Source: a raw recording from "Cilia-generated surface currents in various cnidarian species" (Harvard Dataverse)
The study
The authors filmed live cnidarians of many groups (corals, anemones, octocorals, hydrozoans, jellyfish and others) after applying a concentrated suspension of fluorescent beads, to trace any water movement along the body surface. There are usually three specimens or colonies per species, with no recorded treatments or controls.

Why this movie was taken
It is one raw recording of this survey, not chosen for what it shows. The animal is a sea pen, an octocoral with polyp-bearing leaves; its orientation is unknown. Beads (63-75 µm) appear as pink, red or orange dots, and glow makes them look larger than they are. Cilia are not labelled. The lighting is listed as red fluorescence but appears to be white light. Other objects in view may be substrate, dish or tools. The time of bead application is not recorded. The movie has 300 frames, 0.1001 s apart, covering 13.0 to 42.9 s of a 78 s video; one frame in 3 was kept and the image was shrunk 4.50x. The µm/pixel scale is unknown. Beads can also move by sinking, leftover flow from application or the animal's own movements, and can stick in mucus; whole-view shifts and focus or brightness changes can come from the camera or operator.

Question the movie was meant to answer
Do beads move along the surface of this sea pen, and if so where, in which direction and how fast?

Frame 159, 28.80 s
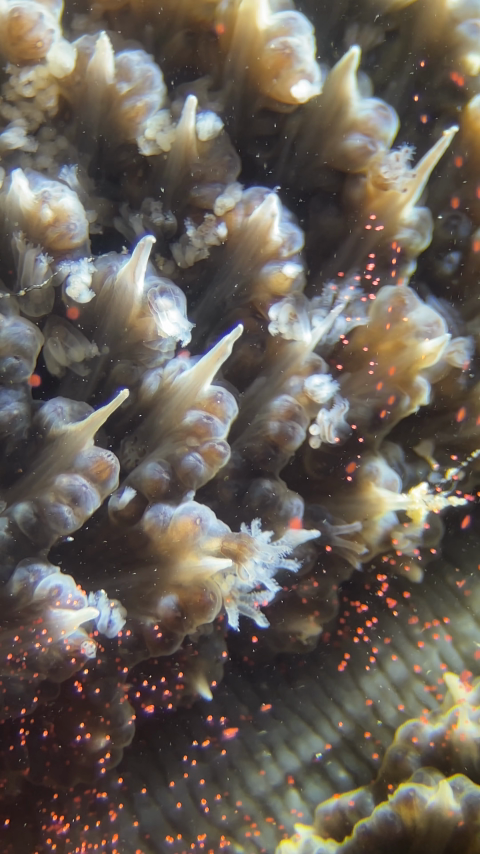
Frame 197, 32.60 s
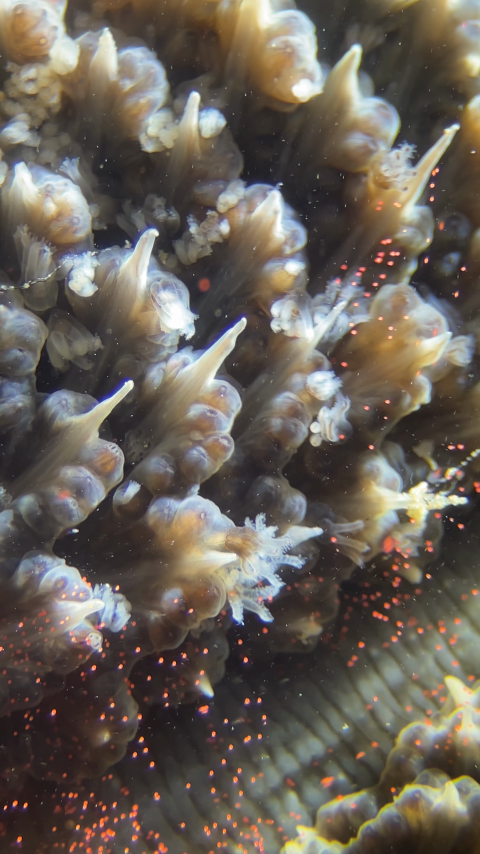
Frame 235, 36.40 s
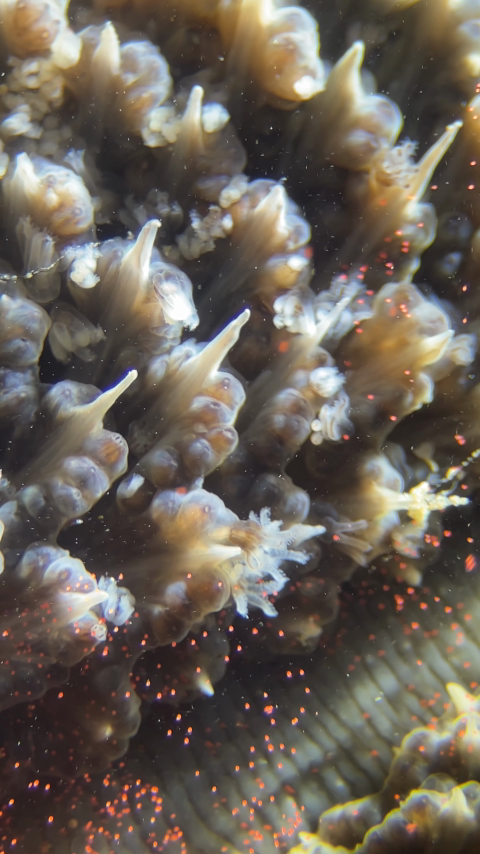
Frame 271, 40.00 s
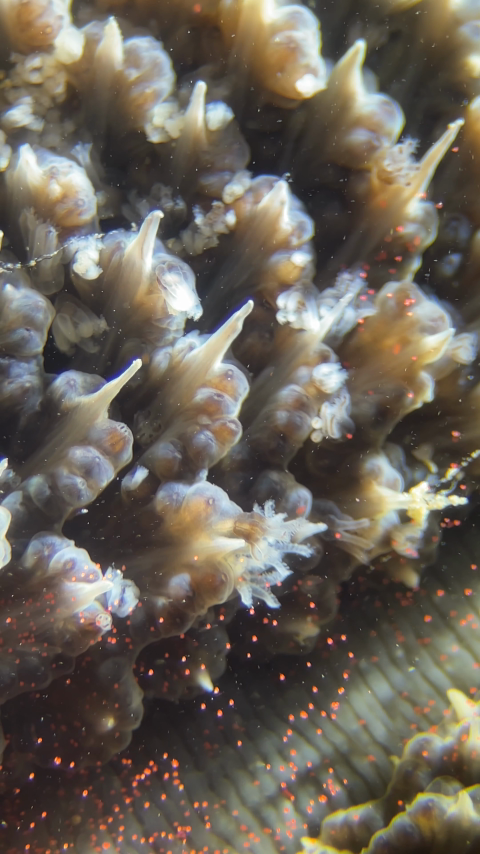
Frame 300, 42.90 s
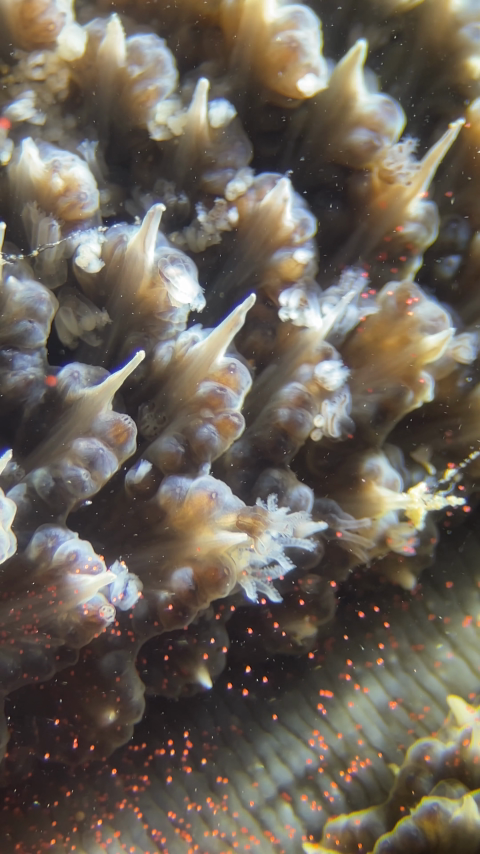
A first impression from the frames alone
A nearly stalled trough current restarts and strengthens more than 13 s after the applicator left. Seen: beads over the ribbed surface are almost still at about 23-25 s, move again from about 27 s, reach about three bead widths per second by 36-40 s, then ease slightly. Established: a leftover jet loses momentum overall, so local growth needs redistribution or a new drive. The leaves beside the trough separate over the same period, although the speed-up begins slightly before their faster motion. Inference: the leaves may draw water in as they open, the current may push the leaves, or polyps may be pumping through the shared canals. Convection and redistributed circulation remain open.

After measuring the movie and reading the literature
Sea pen trough flow reverses after pipetting
In one of three sea pens filmed, water in the groove between two leaves slowed, turned round and sped up for about 15 s after the pipette left; a current already present around the animal is the likeliest cause, but the cause was not tested.

What could not be tested comes first: there is no inert model, no colony with pinned leaves, no depth measurement and no footage before 13 s. The motion below is seen; its cause is inferred. It applies to one colony, 1 of 3 movies.

The first reader saw beads in the groove between two leaves nearly stop at 23-25 s and then speed up long after the pipette had left. That is right. White motes, which trace the water independently of the beads, fall to 3.2 px/s at 22-24 s and rise to 16-17 px/s by 36-43 s. In 145 of 160 same-mote comparisons starting at 23-37 s, the mote was faster along the groove 1.5 s later; 45 of 54 beads were faster after 3 s at 33.5-36.5 s. The groove water did not merely stall: it ran the other way at 16-21 s and reversed near 23 s. Beads at its left end never stopped. A tracer rising into faster water could mimic part of this in a projected view.

The likeliest cause, about 60%, is a current already around the colony, which the groove rejoined as the pipette's eddy died. Far top-right water never stalled, 24.2 then 21.0 px/s. The groove's final 15.8 px/s matches its neighbours at 15.4-16.9, and all six outer regions turned clockwise together. In specimen 1, motes drift before the pipette appears.

Some results count against this. Recovery did not spread outward from the pipette's position. Most groove motes were first detected inside it, so refilling was not seen directly. Water near the groove also strengthened, mid-right from 14.3 to 18.1 px/s. A change in the outer current itself, about 20%, is therefore a serious rival.

The leaves do spread as flow rises (r = 0.88), but step-to-step changes hardly agree (r = 0.14, a weak test). Nearly three quarters of the rise was complete by 31 s, when the leaves were opening little faster than while the flow was reversing. Flow is flat along most of the groove, whereas suction into a closed end should slow; an open-ended groove would escape that test.

Neither of two other specimens shows a comparable event. Specimen 1's beads mostly slow. Specimen 2's late motion is mostly sliding tissue, though a small rise relative to tissue remains.

The source paper reports no surface currents in Pteroeides, and flow sheltering and recirculation are known in gorgonians (nearest paper). What is left is one timed reversal of uncertain cause, most simply a consequence of pipetting into moving water.

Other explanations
(a) The outer current itself strengthened or turned near the trough (dish gyre, convection, tank flow), with no need for eddy decay: about 20%. For: mid-right and trough-right rise and all outer regions rotate. Against: the far top did not rise.
(b) Opening leaves draw water in, or admit more of it: about 12%. For: flow and opening rate both rise (r = 0.88), and the near-simultaneous rise along the trough fits. Against: step-to-step correlation is 0.14 over 13 steps (weak test); 73% of the flow's rise was done by 30.8 s, when opening was 1.55 px/s against 1.10-1.26 at 15-17 s, while the flow was weakening and reversing. Suction into a closed end should slow along the trough; late mote flow is flat at 15.3-16.2 px/s over most of it. I earlier read beads as speeding up along it; motes show only an uncertain rise at the near end. A groove open at both ends would escape this test.
(c) The current pushes the leaves apart: a possible side effect, untested; it does not explain the flow's origin.
(d) Polyps pumping through shared canals: about 2%. No local source or sink was noticed, but none was specifically tested for.
(e) Surface cilia: about 1%. The source paper reports no surface currents in Pteroeides.
(f) Different beads arriving: rejected as the whole cause by same-mote and same-bead gains. Tracers changing depth: about 5%, not excluded.

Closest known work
PMC10038146 (opened by keyword; nearest): gorgonian branches and polyps slow ambient flow, and flow reverses in recirculation zones. Same idea of octocoral structures sheltering water from a free stream. Differs: physical model and simulation, other octocorals, no recovery after a pipette disturbance. Left as new: only a timed reversal and recovery in one sea pen trough, of uncertain cause.
PMC13111671 (opened in parts): same dataset and genus; no cilia-driven surface current in Pteroeides, which fits a non-ciliary cause; time-varying trough flow not described.
PMC12377810 (opened by keyword): pulsating Xenia polyps drive their own flow with a period of about 2.3 s. Differs: this flow rises smoothly over about 15 s.
PMC6625502 (not opened, abstract only): red coral polyp expansion in relation to flow.

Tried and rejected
Arrival of different beads as the whole cause: rejected. Bead-only effects such as settling: rejected, since motes do the same. Whole-view motion: tissue drifts about 1-3 px/s in differing directions. A recovery front spreading from the pipette: looked for and not found. Slowing along the trough, as closed-end suction predicts: not found, flow is flat; the earlier claim that flow increases along the trough is withdrawn.
Measurement faults: unfiltered mote medians in left regions fall to about 3 px/s because moving tissue was tracked. The >6 px/s filter in a check biases outer medians upward, and results in the left regions depend on it: mid-left goes 12.1 to 10.6 with >4 but 12.5 to 14.0 with >6; lower-left 9.3 to 11.6 with >4 but 10.2 to 15.9 with >6. Mid-right and top-right do not depend on it. Trough values use no speed filter in checks, >2 in a check and >3 in the a check boxes. Rib and one upper-leaf-edge tracking failed (match 0.20 and 0.29) and were not used for rates. The end of the a check script failed; its gap analysis was redone in a check.

